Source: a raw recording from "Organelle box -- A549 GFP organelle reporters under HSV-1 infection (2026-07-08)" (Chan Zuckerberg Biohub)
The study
Live A549 human lung adenocarcinoma cells, each well carrying one GFP-tagged organelle marker, were left uninfected or infected with mCherry-tagged herpes simplex virus 1 (HSV-1) at MOI 3 and imaged on a spinning-disk confocal. The collection pairs organelle reporters with label-free phase, nuclear and virus signals. With this marker, 14 uninfected and 21 infected fields were filmed.

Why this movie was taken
It is one uninfected control field, from well A5; no virus was added. Top left: GFP-tagged ATP1B3, a plasma membrane marker, as a maximum projection that may not span the whole cell depth. Top right: label-free phase, one plane. Bottom left: the virus's mCherry channel, which fills infected cells, one plane. Bottom right: Hoechst (DNA), one plane. Seven frames, 3 h apart, from 0 to 18 h after virus was added to the infected wells; 0.351 µm per pixel. Contrast is fixed, with gamma 0.7 for fluorescence; the brightest parts can saturate. Bleaching, drift and focus are uncorrected. Cells can move, divide or detach unseen between frames. Fields of one well may overlap and are not independent replicates. The field was not chosen for what it shows.

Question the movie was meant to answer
Without virus, what do the cells, their ATP1B3 signal and their nuclei look like over 18 h, as a comparison for infected wells?

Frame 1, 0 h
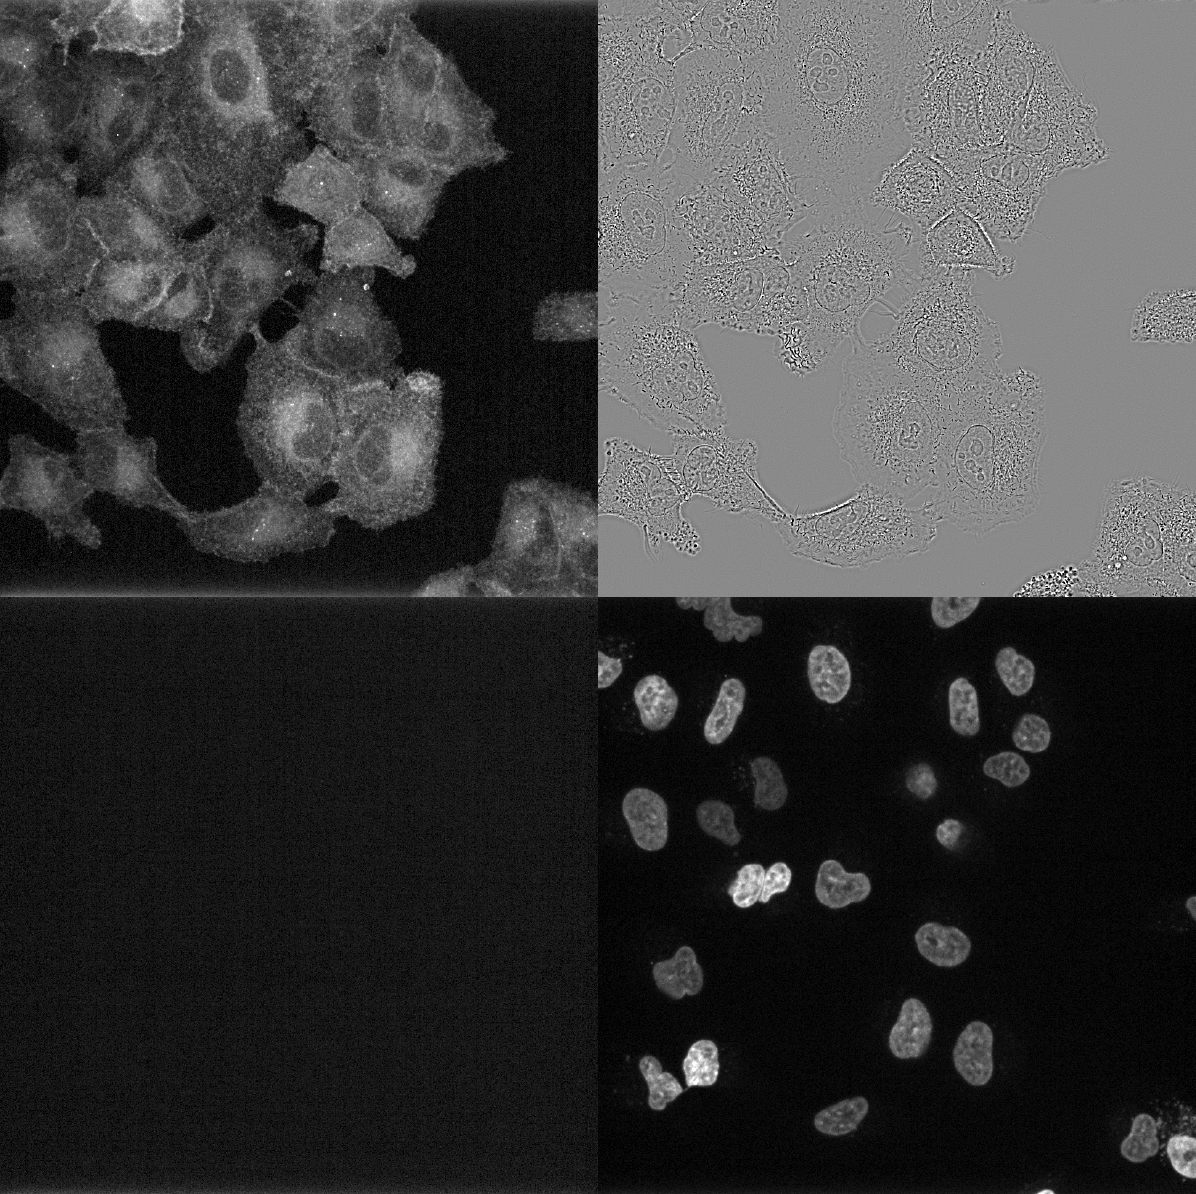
These A549 cells, an epithelial line from human lung adenocarcinoma, are spread as a loose, living sheet, and this virus-free field sets the baseline against which infected wells will be judged. ATP1B3 is the β3 subunit of the Na⁺/K⁺-ATPase; β subunits help the catalytic α subunit fold, leave the ER and reach the plasma membrane (PMC8192048), where the pump exports Na⁺ and imports K⁺. In other work, HSV-1 suppresses host protein synthesis, pushes chromatin to the nuclear edge (PMC5378911) and rounds cells, so membrane, nuclei and shape are all worth following here.

At 0 h the cells look healthy and adherent, covering about two thirds of the field. ATP1B3 covers their surfaces and forms brighter lines at some contacts, where two membranes meet edge-on. It also concentrates beside many nuclei, probably in ER and Golgi on its way to the surface, and in scattered puncta that may be endosomes or lysosomes. Nuclei are in interphase, with textured chromatin and nucleoli visible in phase; some are lobed. One bright, closely apposed pair has a strong ATP1B3 line running between its nuclei and on toward the cell edge, so these are probably two neighbouring cells, perhaps recent daughters, rather than one binucleate cell. Near the lower border, two other nuclei are joined by a short DNA thread. Cells bordering open substrate have room to migrate, and one sends a thin process to its neighbour. No mCherry signal rises above background, as expected without virus.

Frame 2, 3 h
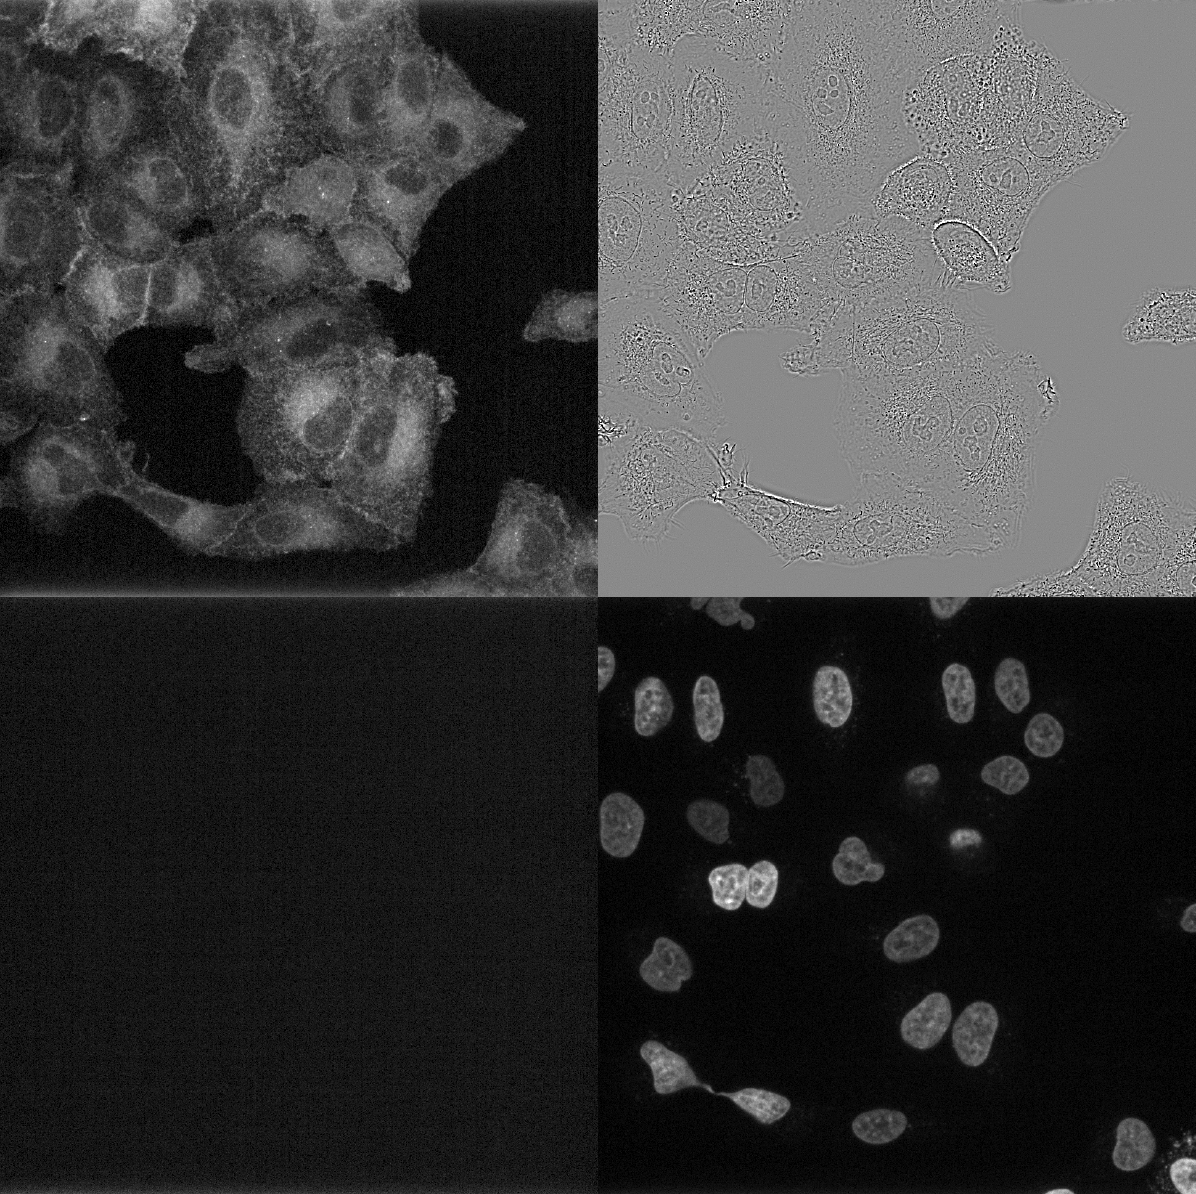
The sheet is remodelling by migration, and two cells at its lower border are pulling on a shared strand of DNA. At 0 h their nuclei lay almost side by side, about 15 µm between centres, joined by a short thread. By 3 h the centres are about 33 µm apart, and the nuclei have tapered toward each other and remain linked by a thin Hoechst-positive chromatin bridge. Such bridges usually form when chromosomes fail to separate in mitosis, through chromosome fusion or unresolved links between chromosomes (PMC10131833). These are therefore probably sisters from an earlier division, with migration putting the bridge under tension. This happens without virus, so nuclear distortion alone cannot be read as infection.

The bright nuclear pair keeps its ATP1B3 line and has a matching edge in phase, so the boundary between these two neighbouring cells is stable.

Elsewhere, cells have closed small gaps and extended into open substrate, and one compact cell at the sheet's edge trails thin fibres, probably retraction fibres. ATP1B3 still marks surfaces, contacts and perinuclear pools, and mCherry stays at background.

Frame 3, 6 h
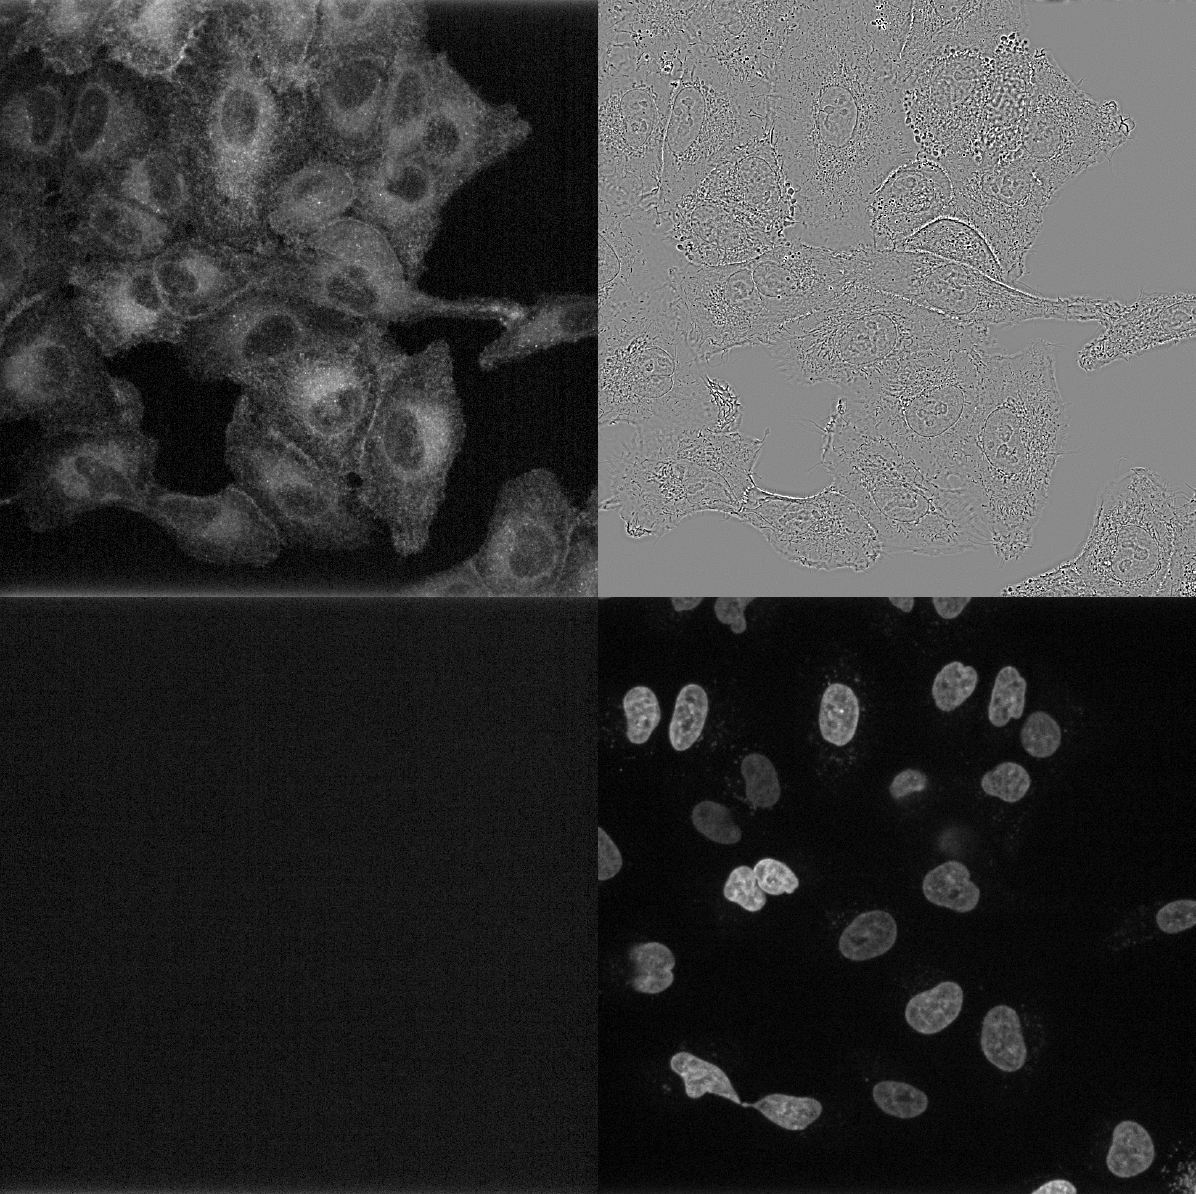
A cell inside the sheet has pushed out toward open substrate and now touches the formerly isolated cell, which has itself extended toward the sheet, through a long, narrow process. Its lobed nucleus at 3 h is probably the one now about 34 µm nearer the open side, oval with a notch and no longer carrying its bleb. Squeezing between neighbours can reshape nuclei this way, so the lobing may be partly reversible. The compact edge cell appears to sit over this migrating neighbour, and its nucleus has blurred, which fits lifting out of the single Hoechst plane better than DNA loss.

The chromatin bridge persists as both nuclei shift together, still about 32 µm apart, so it has withstood at least 3 h of migration without further stretching. Surrounding cells have narrowed the gap beside them. The bright pair stays together, with ATP1B3 still marking their boundary.

Faint cytoplasmic Hoechst specks are clearly more numerous, possibly dye in lysosomes or mitochondrial DNA, although focus may contribute. mCherry remains at background.

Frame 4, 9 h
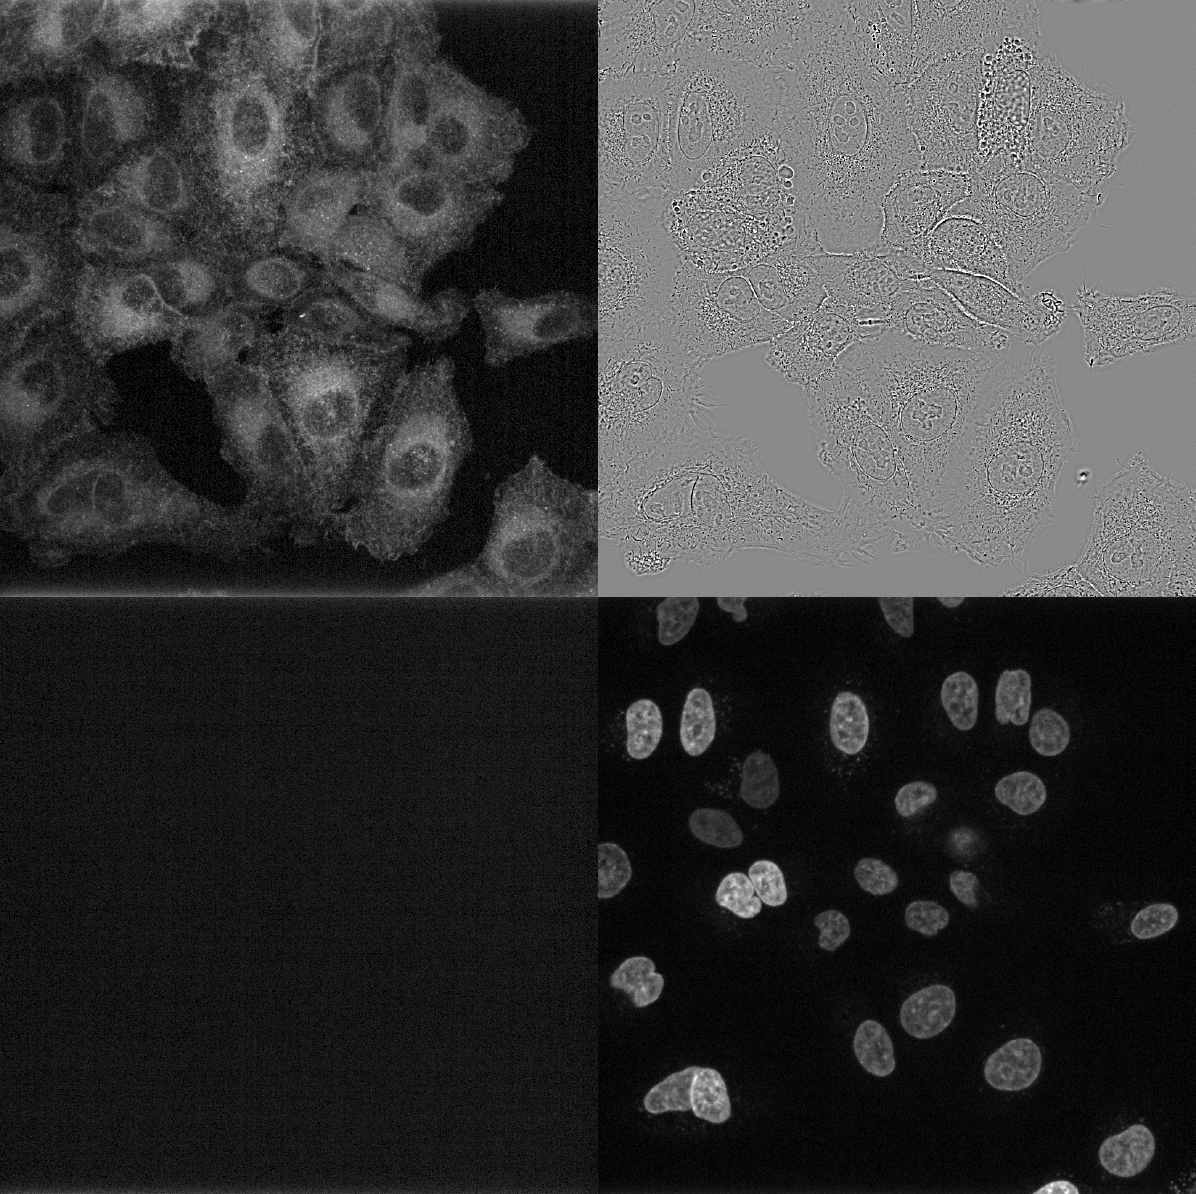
Two cells in the middle of the sheet have probably divided. Their two large nuclei, one in the migrating cell, are replaced by four smaller interphase nuclei in compact cells. Mitosis itself fell between frames, so the pairing is inferred, but a narrow, bright phase structure joining the lower two cells looks like an intercellular bridge with its midbody, which would make them sisters awaiting abscission. The migrating cell's long process has lost contact with the isolated cell, leaving a blebbed end; mitotic rounding could explain the retraction. ATP1B3 already outlines the new cells, whose membrane and pumps are partitioned from the mother.

The chromatin bridge is no longer visible. Its two nuclei, held apart at 6 h, now press together or overlap within what looks like one spread cell. The ATP1B3 line between them runs only where the nuclei touch and joins their nuclear rims, so it may be two apposed nuclear envelopes rather than a cell border. The link may have recoiled or the cells fused through a persistent cytoplasmic connection; in other human cells, DNA trapped in the cleavage plane can end in failed abscission and a binucleate cell (PMC5192180). Two overlapping cells remain possible.

mCherry stays at background, so dividing cells and crowded or paired nuclei belong to this uninfected baseline.

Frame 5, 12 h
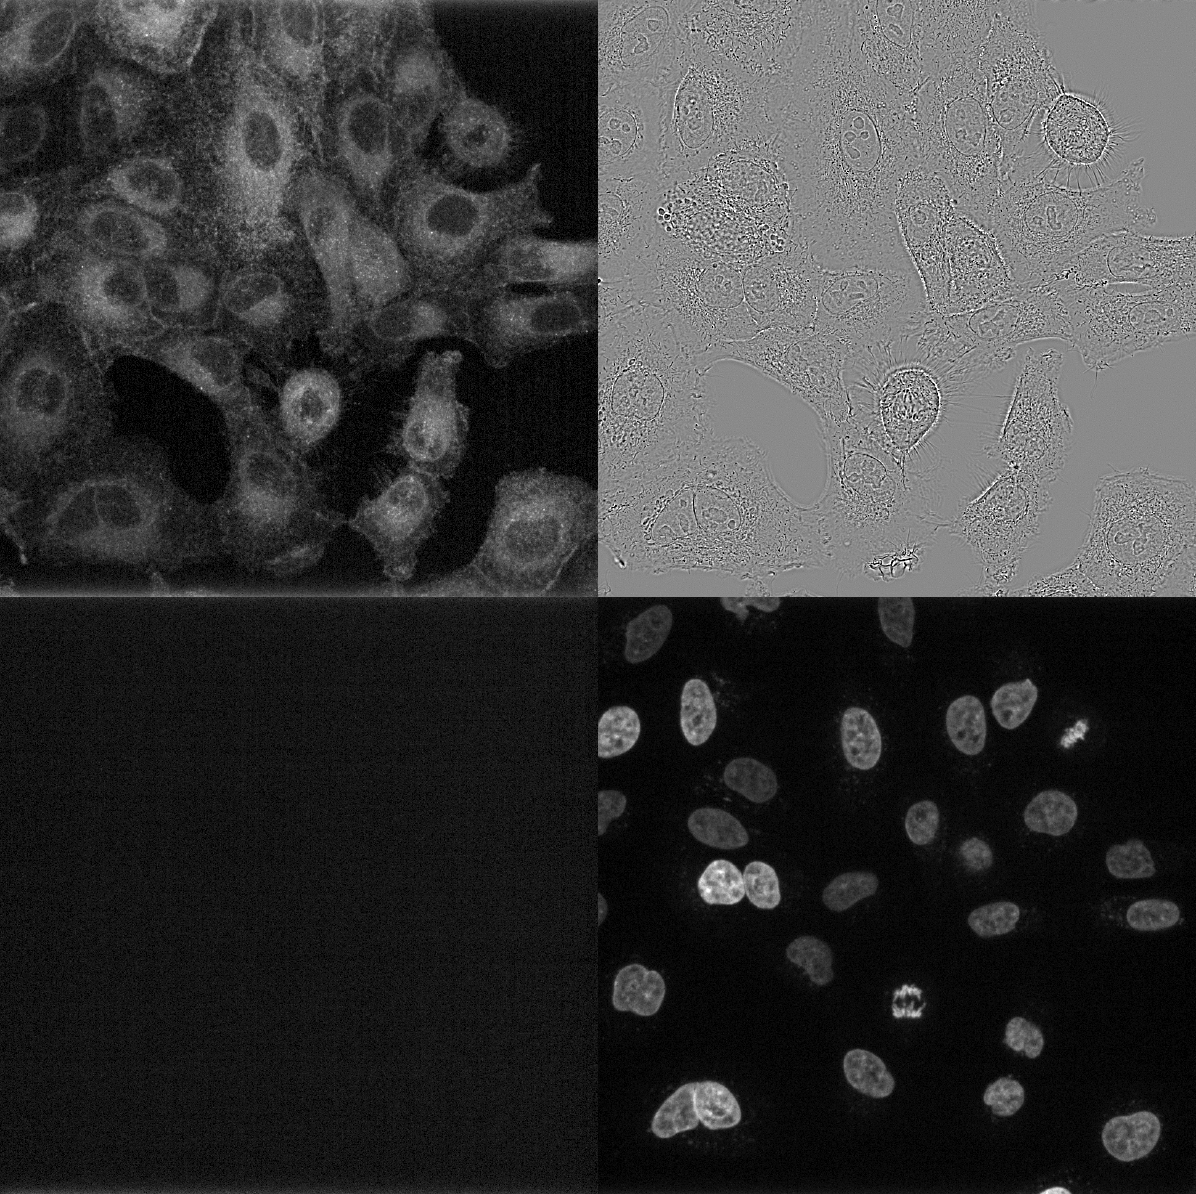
Mitosis is now caught directly in this virus-free sheet. One rounded cell is in anaphase: its large interphase nucleus has been replaced by two parallel chromosome sets about 8 µm apart, with strands still spanning the gap, either trailing arms or incompletely separated chromatin. A second cell, at the sheet's outer edge, has a compact chromosome plate, consistent with metaphase. Both have rounded up but stay tethered by radiating retraction fibres. ATP1B3 stands out in the anaphase cell mainly because this cell was already a bright one at 9 h: its brightest regions have not gained signal, and the metaphase cell is no brighter per area than before it rounded. Rounding therefore gathers the pool around the chromosomes without showing new protein.

The large spread cell near the lower open edge has probably divided: two smaller cells with small interphase nuclei replace it, already respreading.

Only three of the four mid-sheet nuclei seen at 9 h can now be found. The putative midbody is gone too, which could mean abscission, but one sister may have detached or been lost from view, so its end is uncertain. The formerly isolated cell now contacts the sheet, another cell has moved into view beside it, and the nuclei once joined by chromatin remain pressed together.

mCherry stays at background, so rounding alone cannot identify infection; condensed chromosomes distinguish these mitotic cells.

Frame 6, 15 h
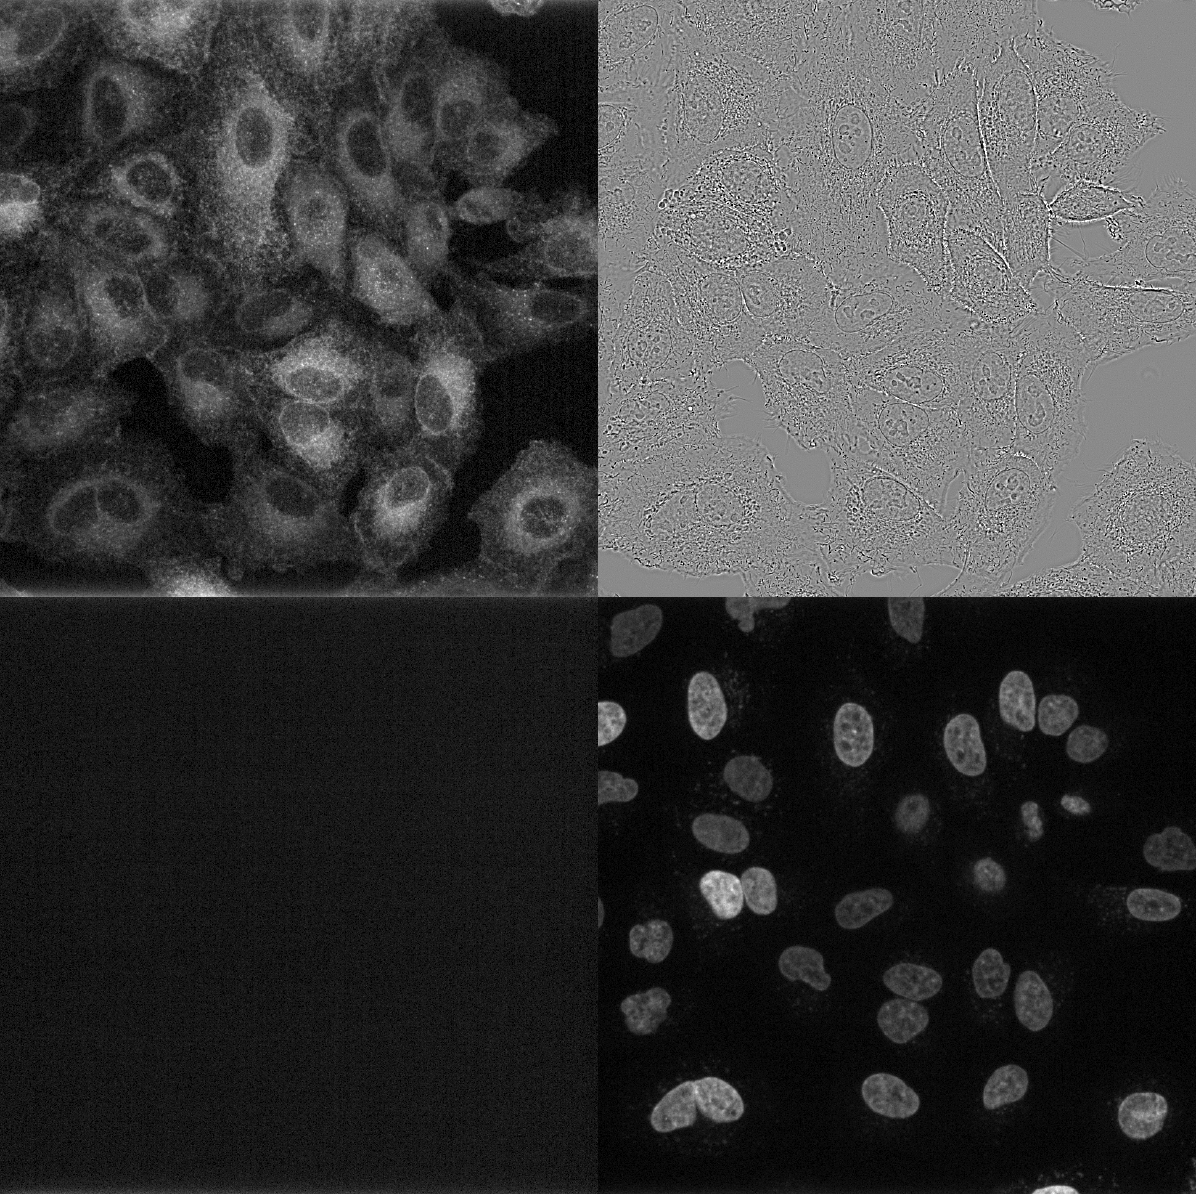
The virus-free sheet is completing several divisions and rebuilding flat, adherent cells. The anaphase cell has become two daughters with smooth, separate interphase nuclei, so the strands between its chromosomes resolved without a visible bridge. Nuclear envelopes have re-formed, and ATP1B3 rims the nuclei and pools mainly on the sides facing away from the sister, consistent with protein in ER and Golgi. The metaphase cell at the outer edge has likewise produced two small nuclei in respread cells.

Nearby, a large interphase nucleus has been replaced by two small, compact, bright ones, and one cell is still narrow and refractile; this division is probably only just finished. At the opposite side, a notched nucleus has probably given rise to two lobed nuclei. Each carries close to half the mother's Hoechst signal, which supports the pairing and argues against gross missegregation; lobing may simply reflect how the envelope re-formed. Near the lower border, one nucleus has shrunk slightly and its nucleoli have faded in phase, perhaps as its cell approaches mitosis.

Spreading and migration have joined the earlier lower-edge daughters to the sheet, closing much of the gap. The formerly bridged nuclei remain pressed together. mCherry stays at background, so small, lobed or paired nuclei also belong to this uninfected baseline.

